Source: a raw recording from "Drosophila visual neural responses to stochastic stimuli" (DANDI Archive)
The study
The authors image neurons of the motion-detection circuit in the optic lobe of living Drosophila during visual stimulation, and alter ion channel expression in single cell types to ask how the timing of excitatory and inhibitory inputs relates to the speed tuning of motion detection.

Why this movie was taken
It is one of many recordings, collected to measure the responses of individual cell types; it was not chosen for what it shows and may be uneventful. This is a control female with no manipulation listed; other flies in the set carry RNAi against the calcium channel cacophony in CT1. Two-photon imaging (930 nm) of lobula terminals of the inhibitory amacrine cell CT1 with GCaMP6f, brighter when calcium rises. One grey fluorescence panel. Clip 0 to 59.69 s, 195 frames, about 0.31 s apart, each averaging 4 raw frames (13 Hz rate assumed; the series header says 3 Hz), so fast changes are blurred. It is an excerpt from mid-session (raw frames 6517-7296 of 11577). The stimulus shown during the clip is not stored. Stripes or uniform flicker are probably stray stimulus light. Frames appear already motion-corrected, which can leave jumps or black margins; bleaching is uncorrected. Light smoothing, fixed contrast; orientation and scale unknown.

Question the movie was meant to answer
Does calcium in the CT1 lobula terminals of a control fly change over time during a visual-stimulus session, and if so where and how?

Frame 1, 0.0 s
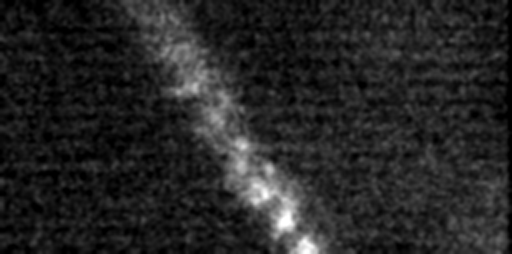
CT1 is a single GABAergic amacrine cell serving one whole optic lobe, and the band crossing this field is its layer of lobula terminals, cut in section. From other work, CT1 sends about one terminal per visual column into medulla layer 10 and lobula layer 1. Thin neurites link the terminals and isolate them electrically, so each behaves almost as a local unit. In the lobula they receive columnar OFF-pathway input, largely from Tm9 and Tm1, and inhibit T5 dendrites, helping these cells prefer one direction of motion. Light decrements there should depolarise a terminal, open voltage-gated calcium channels such as cacophony, and raise the calcium that drives GABA release; GCaMP6f reports that calcium. In this control fly the channels are unmanipulated, so the recording tests how the terminals normally follow visual input.

At the start, GCaMP6f is patchy along the layer: compact bright spots, probably terminals or small clusters of them, stand out at one end, while the other end is dimmer and more diffuse. The brighter terminals may hold more calcium because their columns are being stimulated, but more indicator or better focus there would look the same. Only change over time can separate these.

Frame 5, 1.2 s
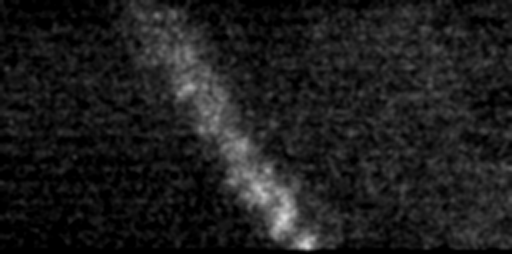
The CT1 terminals probably lose calcium together over this second, along the layer and not only at its bright end. GCaMP6f over the whole layer, taken above the local background, is about a fifth lower by 0.6 to 0.9 s and still low at 1.2 s. The third cluster from the bright end falls by about a quarter within 0.3 s, the second by about 15% by 0.6 s, and terminals midway along the layer by over a quarter by 0.9 s; the dimmer half falls too. A simple reading is that OFF drive shared by many columns is fading: fewer calcium channels open, and pumps and buffers clear what entered. GCaMP6f's decay, a few hundred milliseconds in other work, fits that pace. Electrically isolated terminals can fall together if their columns see the same change.

Tissue movement is the main rival, since a correction margin appears at 0.6 s. Sideways slip should move signal within the layer, not remove a fifth of it, but a change of depth could do so. A later rise in the same terminals, with their shapes unchanged, would be stronger evidence for calcium.

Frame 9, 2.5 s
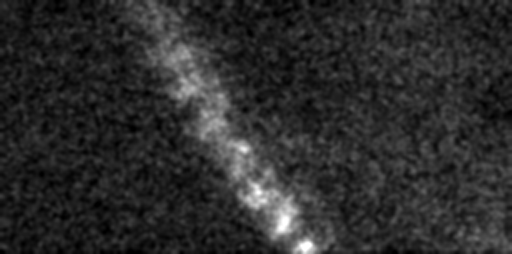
The CT1 terminals probably regain calcium together. GCaMP6f over the whole layer starts to climb by 1.5 s and is about 15% higher at 2.2 to 2.5 s than at 1.2 s. The third cluster from the bright end rises by about a fifth, terminals midway along the layer by about a quarter, and the dimmer half joins with a smaller, uneven gain. This is the return in the same terminals that the fall at 0 to 1.2 s called for, and it suits renewed OFF input to many columns reopening calcium channels at once.

The clusters look softer at 1.8 s and compact at 2.5 s, but outlines this dim change from frame to frame with photon noise, so shape alone says little. The gain in signal above background is the better guide, and it builds over four samples. The background is lightest at 2.5 s, yet it was darker at 2.2 s when the layer was already up, so stray light does not explain the rise. Without the stimulus record, an OFF cause remains a guess.

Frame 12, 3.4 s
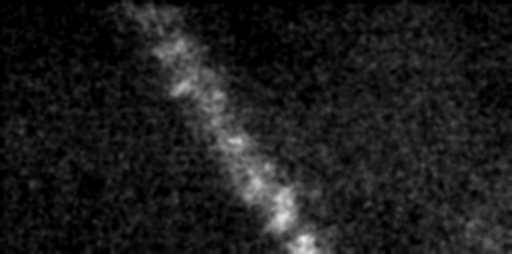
The CT1 terminals rise a little further and then start to lose calcium together, probably. GCaMP6f over the layer is highest at 2.8 to 3.1 s, then drops by about 13% in one 0.3 s step at 3.4 s. The third cluster from the bright end falls most, by about a quarter, terminals midway along the layer by a similar amount, and the second cluster by less than a tenth. Tissue without terminals darkens at the same frame, but the fall remains once that background is removed, so less stray light is not the cause.

Closing of calcium channels across many columns, with clearance of what had entered, would give this pattern. One frame cannot show whether the fall will last, and the layer has shifted slightly. If the darker background meant a darker screen, the OFF pathway should raise calcium soon; the terminals are moving the other way, although a response could be delayed.

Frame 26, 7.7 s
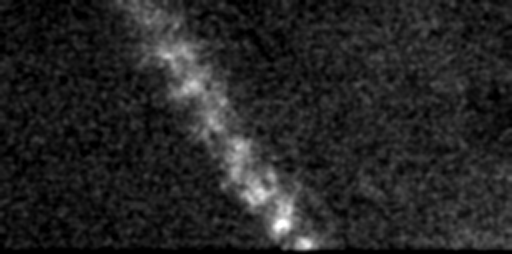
The CT1 terminals probably go through a large shared fall and rise in calcium. GCaMP6f over the whole layer, already falling at 3.4 s, reaches its low at 4.0 s, about a third below its 2.8 s level, and is back near mid-range by 4.9 s. It dips slightly at 5.5 s, then climbs to a new high at 7.1 s and stays up at 7.7 s. Both ends take part: at 4.0 s the outermost and fourth clusters and the dim end lose roughly two fifths of their 3.1 s signal, the second cluster less.

The fall runs over three to four samples and the later climb over several more, too long for photon noise or a single misplaced frame. Background around the layer does not follow it, which argues against stray light. Wide-field visual input is the likeliest driver, because terminals that are electrically isolated could then rise and fall together through their own columns. A change in the fly's state that alters OFF-pathway gain is another possibility. Movement in depth is not excluded, but it would have to dim terminals all along the layer at once while leaving their arrangement intact.

The background had darkened at 3.4 s. The terminals fell further and rose only after 4.3 s, so a simple prompt OFF response is not supported.

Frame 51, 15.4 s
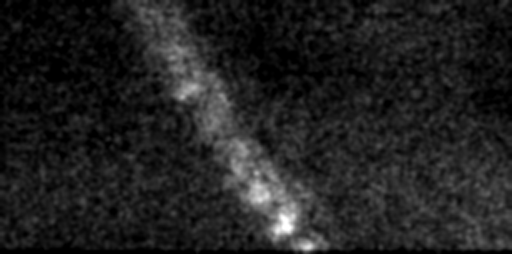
The CT1 terminals probably share another slow fall and rise in calcium, with local differences on top. GCaMP6f over the layer stays high to 8.9 s, sinks by about a quarter to a low at 10.5 s when clusters at both ends are down, recovers by 12.3 s, dips again at 13.2 s and is near mid-range from 14.2 to 15.4 s. Wide-field input waxing and waning could drive this, with calcium channels opening in many columns at once.

The second dip is less uniform. At 13.2 s the third cluster from the bright end, the midway cluster and the dim end fall, while the second cluster keeps its signal. The third cluster is strong again by 15.4 s. The midway cluster peaks three times, at about 8.3, 11.7 and 14.8 s, and neighbours do not follow each peak. Those differences suit local OFF input to electrically isolated terminals. A tilted focal plane could also make terminals differ, so the local part is less secure than the shared part.

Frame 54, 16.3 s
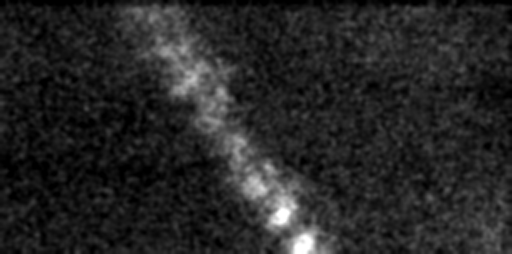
The CT1 terminals show at most a small shared gain in calcium over this second. GCaMP6f over the layer edges up by about 7% by 16.0 to 16.3 s, the second cluster from the bright end by about a tenth, while the third holds the level it had at 15.4 s. A slight increase in OFF drive to several columns would do this, but the change is only about twice the frame-to-frame noise.

The outermost cluster looks much larger and brighter at 16.3 s, mostly because the tissue has been shifted along the layer, moving the correction margin to the opposite edge and bringing into view a terminal that was cut off at 15.4 s. The third cluster looks spread out at 15.7 s and compact at 16.0 s with hardly any change in its total signal, so that difference in shape is not evidence for calcium or against it. The dimmer half keeps its diffuse GCaMP6f, and the bright-to-dim difference among terminals persists, probably set by indicator level, focus or resting calcium.

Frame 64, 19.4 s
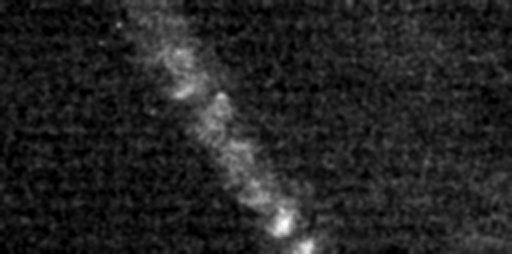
The second CT1 terminal cluster from the bright end briefly goes its own way, while the layer as a whole drifts down in calcium, probably. GCaMP6f in the second cluster rises by roughly a tenth or more to a peak at 18.5 s as the third and fourth clusters are falling, then drops by about a tenth at 18.8 s and by about a fifth by 19.1 s. A short OFF input to one column could do this: calcium enters through voltage-gated channels, is cleared within a few hundred milliseconds, and spreads little to electrically isolated neighbours. The peak itself rests on one sampled frame.

From 17.8 to 19.4 s the layer loses about an eighth of its signal. The third cluster falls most, by about 30%, the outermost and second clusters less, and the dim end only slightly. Part of the outermost cluster's decline is cropping as it slides toward the field edge. Waning input shared by neighbouring columns is the simplest reading of the rest. The tissue shift at 18.8 s is small compared with a cluster and should not remove signal from several of them.

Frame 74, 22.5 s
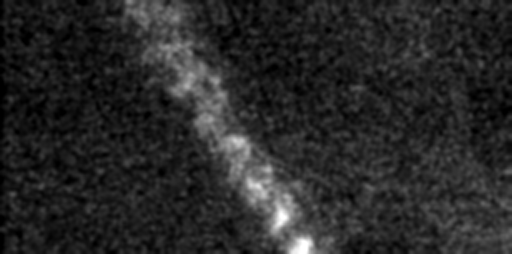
The CT1 terminals probably share a clear fall and then rise in calcium. GCaMP6f over the layer sinks to a low at 20.3 s, then climbs by more than a third to a high at 21.5 s and stays close to it until 22.2 s, slipping slightly by 22.5 s. The fourth and third clusters from the bright end gain the most, by about 70% and 60%, the second by about 40% and the midway cluster by a similar fraction; the dim end rises by about a quarter. By 22.5 s the second cluster has partly fallen back while the third and fourth hold more of their gain.

The rise builds over four successive frames, continues through changes in the correction margin, and is absent from tissue away from the layer, so stray light, one misplaced frame or sideways slip explain it poorly. The clusters keep the same arrangement when dim and when bright, as if their gain had changed and not their position. OFF input reaching many columns could open calcium channels in all their terminals, with the uneven decay reflecting local input and clearance. Movement in depth is not fully excluded, and without the stimulus record the rise cannot be tied to a visual event.

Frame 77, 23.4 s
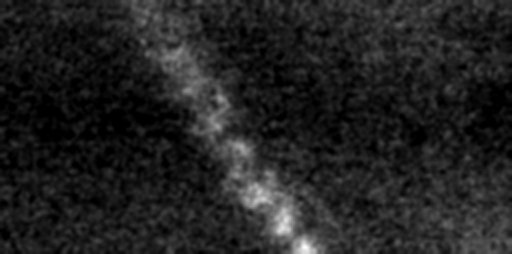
The CT1 terminals probably lose the shared calcium of the last note. GCaMP6f over the layer drops by about 15% within 0.3 s at 22.8 s and stays there at 23.1 and 23.4 s. The fourth cluster from the bright end falls by about a quarter and the second by nearly as much at 23.1 s; the midway cluster declines throughout, and the dim end falls later, from 22.8 s on. That pace suits calcium channels closing as OFF drive stops, with pumps and buffers clearing what entered.

The ends of the event differ among terminals. By 23.4 s the third and outermost clusters have recovered, the second only partly, and the midway cluster is at its lowest. Divided local input to isolated terminals would produce that, although a tilt of the focal plane could mimic it. The clusters look smoother while dim and crisper at 23.4 s, but the layer's total signal hardly changes between 23.1 and 23.4 s, so the smoothing is not what lowered it.

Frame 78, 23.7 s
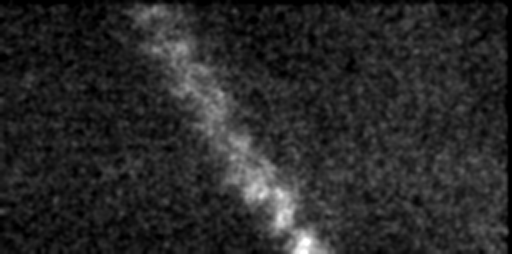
The CT1 terminals may be starting to regain calcium: GCaMP6f over the layer is about a tenth higher than 0.3 s earlier. The second cluster from the bright end is back to its 22.5 s level, and the third, slightly brighter, is above it. The fourth has barely begun to recover and the midway cluster stays at its low. Returning OFF input that reaches some columns first could do this, opening calcium channels there while others remain quiet.

This step also brings one of the larger tissue jumps, with correction margins at two edges, so a single frame is weak evidence. The outermost cluster's gain is partly more of it coming into view. The second cluster looks stretched into two spots and the fourth has lost its core, but such outlines are near the noise. The darker mid-field background of 23.4 s has lifted; the gain is measured above background, so stray light should contribute little.

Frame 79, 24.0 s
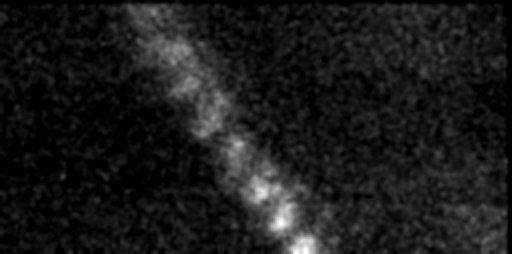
The CT1 terminals probably continue to regain calcium. GCaMP6f over the layer rises again, by about 6%, making two upward steps in a row and roughly a fifth since 23.4 s. The midway cluster and the terminals between it and the fourth cluster gain most; the second and fourth clusters rise slightly, and the third and the dim end hold. Background away from the layer darkens sharply at this frame, so added stray light cannot explain the gain. If the screen did darken, OFF input could be opening calcium channels across several columns, but the rise had begun in the frame before and the stimulus record is missing.

The cores look brighter and the gaps between them darker, which is partly a lower background and steadier tissue. Better resolution would redistribute signal within the layer, however, and here the total goes up. A rise that persists would favour calcium.

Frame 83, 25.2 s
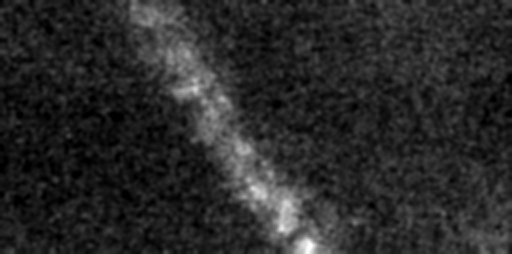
The CT1 terminals probably hold raised calcium together for about a second. GCaMP6f over the layer climbs to 24.3 s, about 30% above its 23.4 s low, and stays near that level to 25.2 s. Terminals between the fourth and midway clusters rise by about a fifth and hold until 24.9 s, the fourth cluster gains by a similar amount, and the dim end is highest at 25.2 s. The third cluster from the bright end keeps its signal within about a tenth throughout, so it does not fade while the second stays bright. Continued OFF input to many columns could keep calcium channels open, and terminals that are electrically isolated would then agree because their inputs do.

The rise outlasts the dark background of 24.0 s, which had lightened again by 24.3 s, so stray light does not set it. By 25.2 s the second cluster is about 8% lower, too little to separate from noise, and the terminals beyond the fourth cluster have lost part of their gain. Local differences are small here beside the shared elevation.

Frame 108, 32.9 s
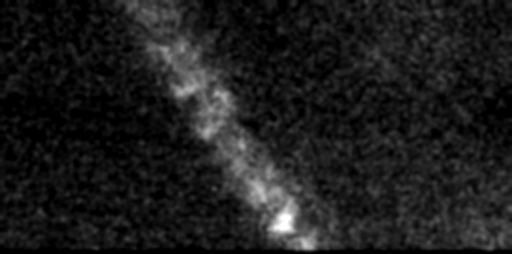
The CT1 terminals probably go through two shared falls in calcium, each followed by recovery. GCaMP6f over the layer declines from 25.8 s, drops at 27.7 s to nearly a quarter below its 25.2 s level with every cluster down, and is back up by 29.2 s. It falls again by about a fifth at 30.2 s, recovers by 30.8 s and edges upward to 32.9 s. Wide-field OFF input that lapses and returns could close and reopen calcium channels in many columns, with clearance setting the speed of each fall.

Some terminals depart from the shared course. The midway cluster is strong at 28.6 s, strongest at 29.2 s and stays higher than its neighbours through the second fall. Terminals between it and the fourth cluster are strong from 32.0 to 32.9 s. The second cluster ends about a tenth above its 25.2 s level, too small a gain to call a local response. The bright core seen in it at 32.9 s shares the frame with a general upturn. Much of the outermost cluster's lower signal is cropping.

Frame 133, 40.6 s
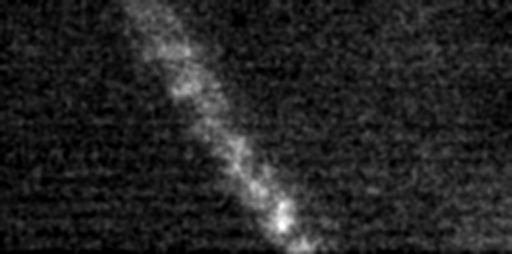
The CT1 terminals probably share a long fall and recovery in calcium, and the second cluster from the bright end then adds the clearest local rise so far. GCaMP6f over the layer drops by about a quarter between 33.2 and 33.8 s, is lowest at 34.2 s with both ends reduced, stays low to 34.5 s and returns to a high from 36.6 to 38.8 s. It falls again, by about a fifth, by 39.4 to 39.7 s, and has partly recovered at 40.6 s. Wide-field OFF drive that lapses and returns could set these waves, closing and reopening calcium channels across many columns.

The second cluster climbs for about four seconds, gaining roughly 70% from 34.2 to 38.2 s. The third peaks earlier and about half as strongly, and is slipping back at 38.2 s while the second is still rising. The fourth peaks at 36.9 s. A change of focus would not easily drive one terminal smoothly upward over a dozen frames while its neighbours turn down, so added local input or slower clearance in that column is probable, with tilt a weaker rival. The background does not change consistently opposite to the terminals: it is dark during the low at 34.5 to 35.1 s as well as during the rise at 36.6 s. It gives no support for an OFF response.

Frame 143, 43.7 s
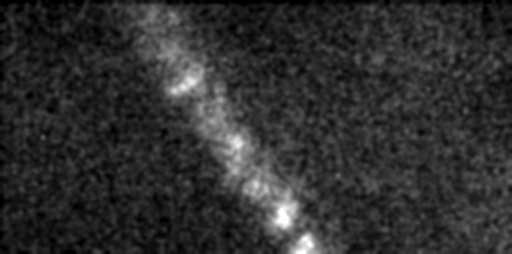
The CT1 terminals probably rise, dip and rise again in calcium together. GCaMP6f over the layer climbs from 40.6 to 41.5 to 41.8 s, falls by about an eighth at 42.2 s, bottoms at 42.5 s and recovers by 43.4 s. The second cluster from the bright end follows the first rise and peaks at 41.5 s, but its dip is modest. The fourth and midway clusters are high at 41.5 s, lose about a fifth at 42.2 s and are high again by 43.4 s. Widespread OFF input, pausing briefly, could do this, since calcium channels would reopen and calcium be cleared in many columns in step.

The third cluster is the exception: it loses about a quarter by 42.5 s and stays low until 43.1 s while the fourth and midway clusters are already recovering. That lag suits separate local input to isolated terminals, although a small tilt could contribute. The clusters look smooth at 42.2 s and compact at 42.8 s, but it is their total signal above background that changes, which blurring alone would barely alter. The outermost cluster's gain at 43.7 s is at least partly more of it coming into view.

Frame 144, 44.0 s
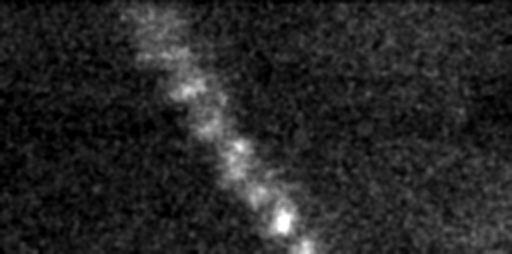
The CT1 terminals show no secure calcium change over this 0.3 s, because the layer slides slightly toward its brighter end and different parts of each terminal are probably being sampled. The outermost cluster shrinks as it moves past the field edge, so its decline is largely cropping, just as its gain at 43.7 s was largely exposure.

Interior terminals change unequally. The cluster midway along the layer loses its bright elongated core, while GCaMP6f gathers into a modest spot between it and the fourth cluster. The second cluster stays bright and becomes more compact, and the third changes little. Background around the middle of the layer darkens, so less stray light may deepen the midway loss but cannot explain the new spot. Local OFF input to one column, with clearance in another, could produce this pattern, but so could a small change of focal plane. The new spot would need to persist without further movement to favour calcium.

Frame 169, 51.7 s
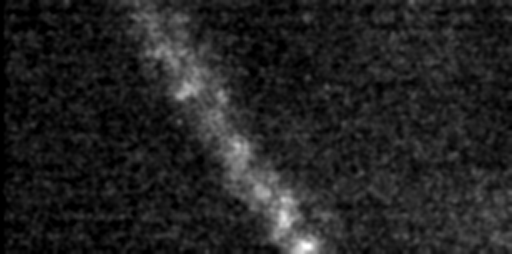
The CT1 terminals probably share one more fall and rise in calcium, after which the bright-end clusters decline at different times. GCaMP6f over the layer is about 15% lower at 45.8 s than at 44.6 s, climbs to a high at 47.1 to 47.7 s, then drifts down to 51.7 s. Nearly every cluster joins the rise: the midway cluster and the terminals beside it gain about a third, the second and fourth about a quarter. OFF input returning to many columns could open calcium channels in all their terminals, and a slow loss of that drive would let clearance lower the signal.

The decline is uneven. The second cluster from the bright end falls from 48.0 s to a low at 51.1 s, losing over a quarter, while the third rises at 49.2 to 49.5 s and holds until 50.8 s before dropping. The outermost cluster does not decline with them. That order suits separate local inputs, though a tilted focal plane could imitate it. The spot noted at 44.0 s beyond the fourth cluster weakens by 46.5 s, and the signal there peaks at 47.1 s with the shared rise, so it is not a separate lasting response.

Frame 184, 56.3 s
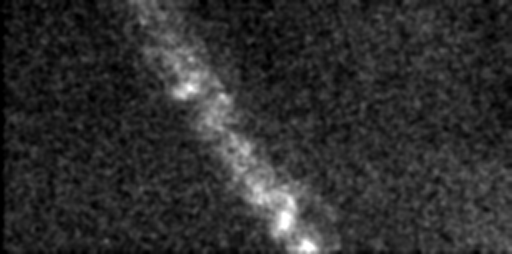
The CT1 terminals probably share a deep low in calcium and then a slow recovery. GCaMP6f over the layer falls by about 15% from 52.0 s to a low at 52.9 s, then climbs unevenly, with a small setback at 54.8 to 55.1 s, to about 30% above that low at 56.3 s. The third and second clusters from the bright end are lowest at 52.9 s. The third recovers first, by more than half to 53.8 s; the second climbs more steadily and is nearly half higher at 56.3 s. The midway cluster turns upward last, mostly after 54.8 s, and is strongest at 56.3 s. Renewed OFF input could reopen calcium channels in these columns, with the different delays reflecting local drive. The recovery also shows that the decline by 51.7 s was not lasting bleaching.

The outermost cluster is not reduced at 52.9 s, so the low is not a uniform loss of excitation, and the sharp correction margins do not track the rise. Background is dark at 52.9 s and light at 54.2 and 56.3 s, but the recovery continues at 55.4 to 56.0 s when it is intermediate and remains after background is removed. Depth change is still possible for part of it.

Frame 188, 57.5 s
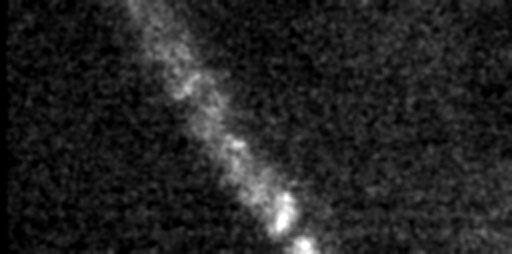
The CT1 terminals probably hold high calcium together here, while the midway cluster starts to lose its share. GCaMP6f over the layer stays at or slightly above its 56.3 s level, and the second cluster from the bright end gains about a tenth at 56.6 s and keeps it. Sustained OFF drive to many columns could hold calcium channels open in this way. The second cluster stays bright as the background darkens again by 57.5 s, so stray light explains little of its strength.

The midway cluster declines slowly to 57.2 s, then drops by more than a tenth at 57.5 s, about a fifth below 56.3 s in all. Its signal is only slightly lower at 56.9 s, so most of the fall is recent. Waning OFF input to that column would allow clearance at this pace while an isolated terminal elsewhere kept its own drive. The third cluster peaks at 56.9 s, and the fourth dips at 56.6 s and rises to 57.5 s. Such brief exchanges are near the frame-to-frame noise, and a tilting focal plane remains a rival for the midway fall.

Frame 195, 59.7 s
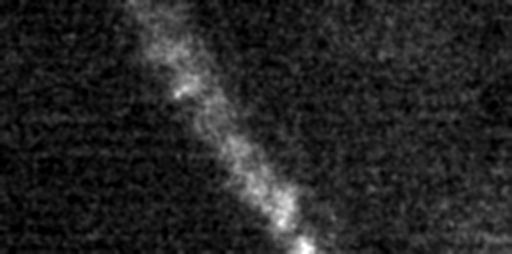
The CT1 terminals probably share a last fall in calcium and a partial recovery. GCaMP6f over the layer drops by about 15% between 57.5 and 58.5 s, stays low to 59.1 s and regains about two thirds of the loss at 59.4 s. The second cluster from the bright end declines from 57.8 s, not suddenly at 59.1 s, and ends about 15% below its 57.5 s level. Waning OFF input would close calcium channels in many columns and let clearance bring the signal down at this pace.

The midway and third clusters fall and recover with the layer: both are low at 58.5 s and up by roughly a quarter to two fifths at 59.4 s. The outermost cluster does the same, although its final drop rests on one frame. The midway cluster is therefore not moving opposite to the second over most of this interval. The fourth cluster varies less and its small spot is no more than flicker. The clip ends with signal back near mid-range, so calcium in these terminals probably has no lasting trend here, and no change can be assigned to a visual event.

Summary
CT1 is one GABAergic amacrine cell with about one lobula terminal per column. From other work, these terminals act almost as separate local units, receive OFF-pathway input mainly from Tm9 with some from Tm1 (PMC6338461), and inhibit T5 dendrites. OFF bars raise their calcium and ON bars at the same place lower it (PMC8371135).

In this movie GCaMP6f over the whole layer rises and falls repeatedly, about 8% (SD) around its mean, with lows every two to seven seconds. The deepest are at 4.0, 10.5, 20.3, 23.1, 27.7, 30.2, 34.2, 39.7 and 52.9 s, and highs include 7.1, 24.3, 37.5, 41.8, 47.4 and 56.9 s. A typical fall takes a fifth to a third of the signal over one to four frames. Clusters at both ends usually take part. On top of this, single clusters depart from the layer: the second gains about 70% from 34.2 to 38.2 s and outlasts its neighbours, and the third lags at 42.5 to 43.1 s. The bright-to-dim arrangement of terminals persists, and the layer shows no net bleaching.

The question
Yes, the signal changes over time, along the whole layer, mostly in shared waves lasting one to several seconds, with smaller local differences. Calcium is the probable cause. The same terminals appear in the same arrangement when dim and when bright, scaled by about a quarter; blurring would have changed their contrast far more than their brightness. The waves do not follow residual sideways shifts, the stray-light background or most tissue beside the layer. Movement in depth is the remaining rival. The fast sharpening and softening of single clusters is mostly photon noise. Durations assume the 13 Hz rate. Another control fly shows similar shared waves of larger size and a second shows much weaker ones, so their strength varies among flies or with the stimulus. Without the stimulus record, no change can be called a visual response.

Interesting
First, terminals thought to be electrically isolated rise and fall together. Shared wide-field input to their separate columns could do this, as could a change of behavioural state or some coupling within the cell. I am fairly confident of the shared change and unsure of its source. Comparing a known full-field stimulus with single-column flashes, while tracking walking and a calcium-insensitive marker, would separate these.

Second, two of three flies with cacophony RNAi in CT1 show even larger slow waves. Knockdown may be partial, other calcium channels may contribute, or those clips may hold different stimuli. Confidence is low, with so few clips; aligning recordings to the stimulus would test it.

Third, the second cluster's slow rise to 38.2 s outlasts that of its neighbours. It may reflect local drive or slower clearance in one column, and my confidence is moderate because tilt could contribute. Fast volumetric imaging with small OFF flashes would test it.

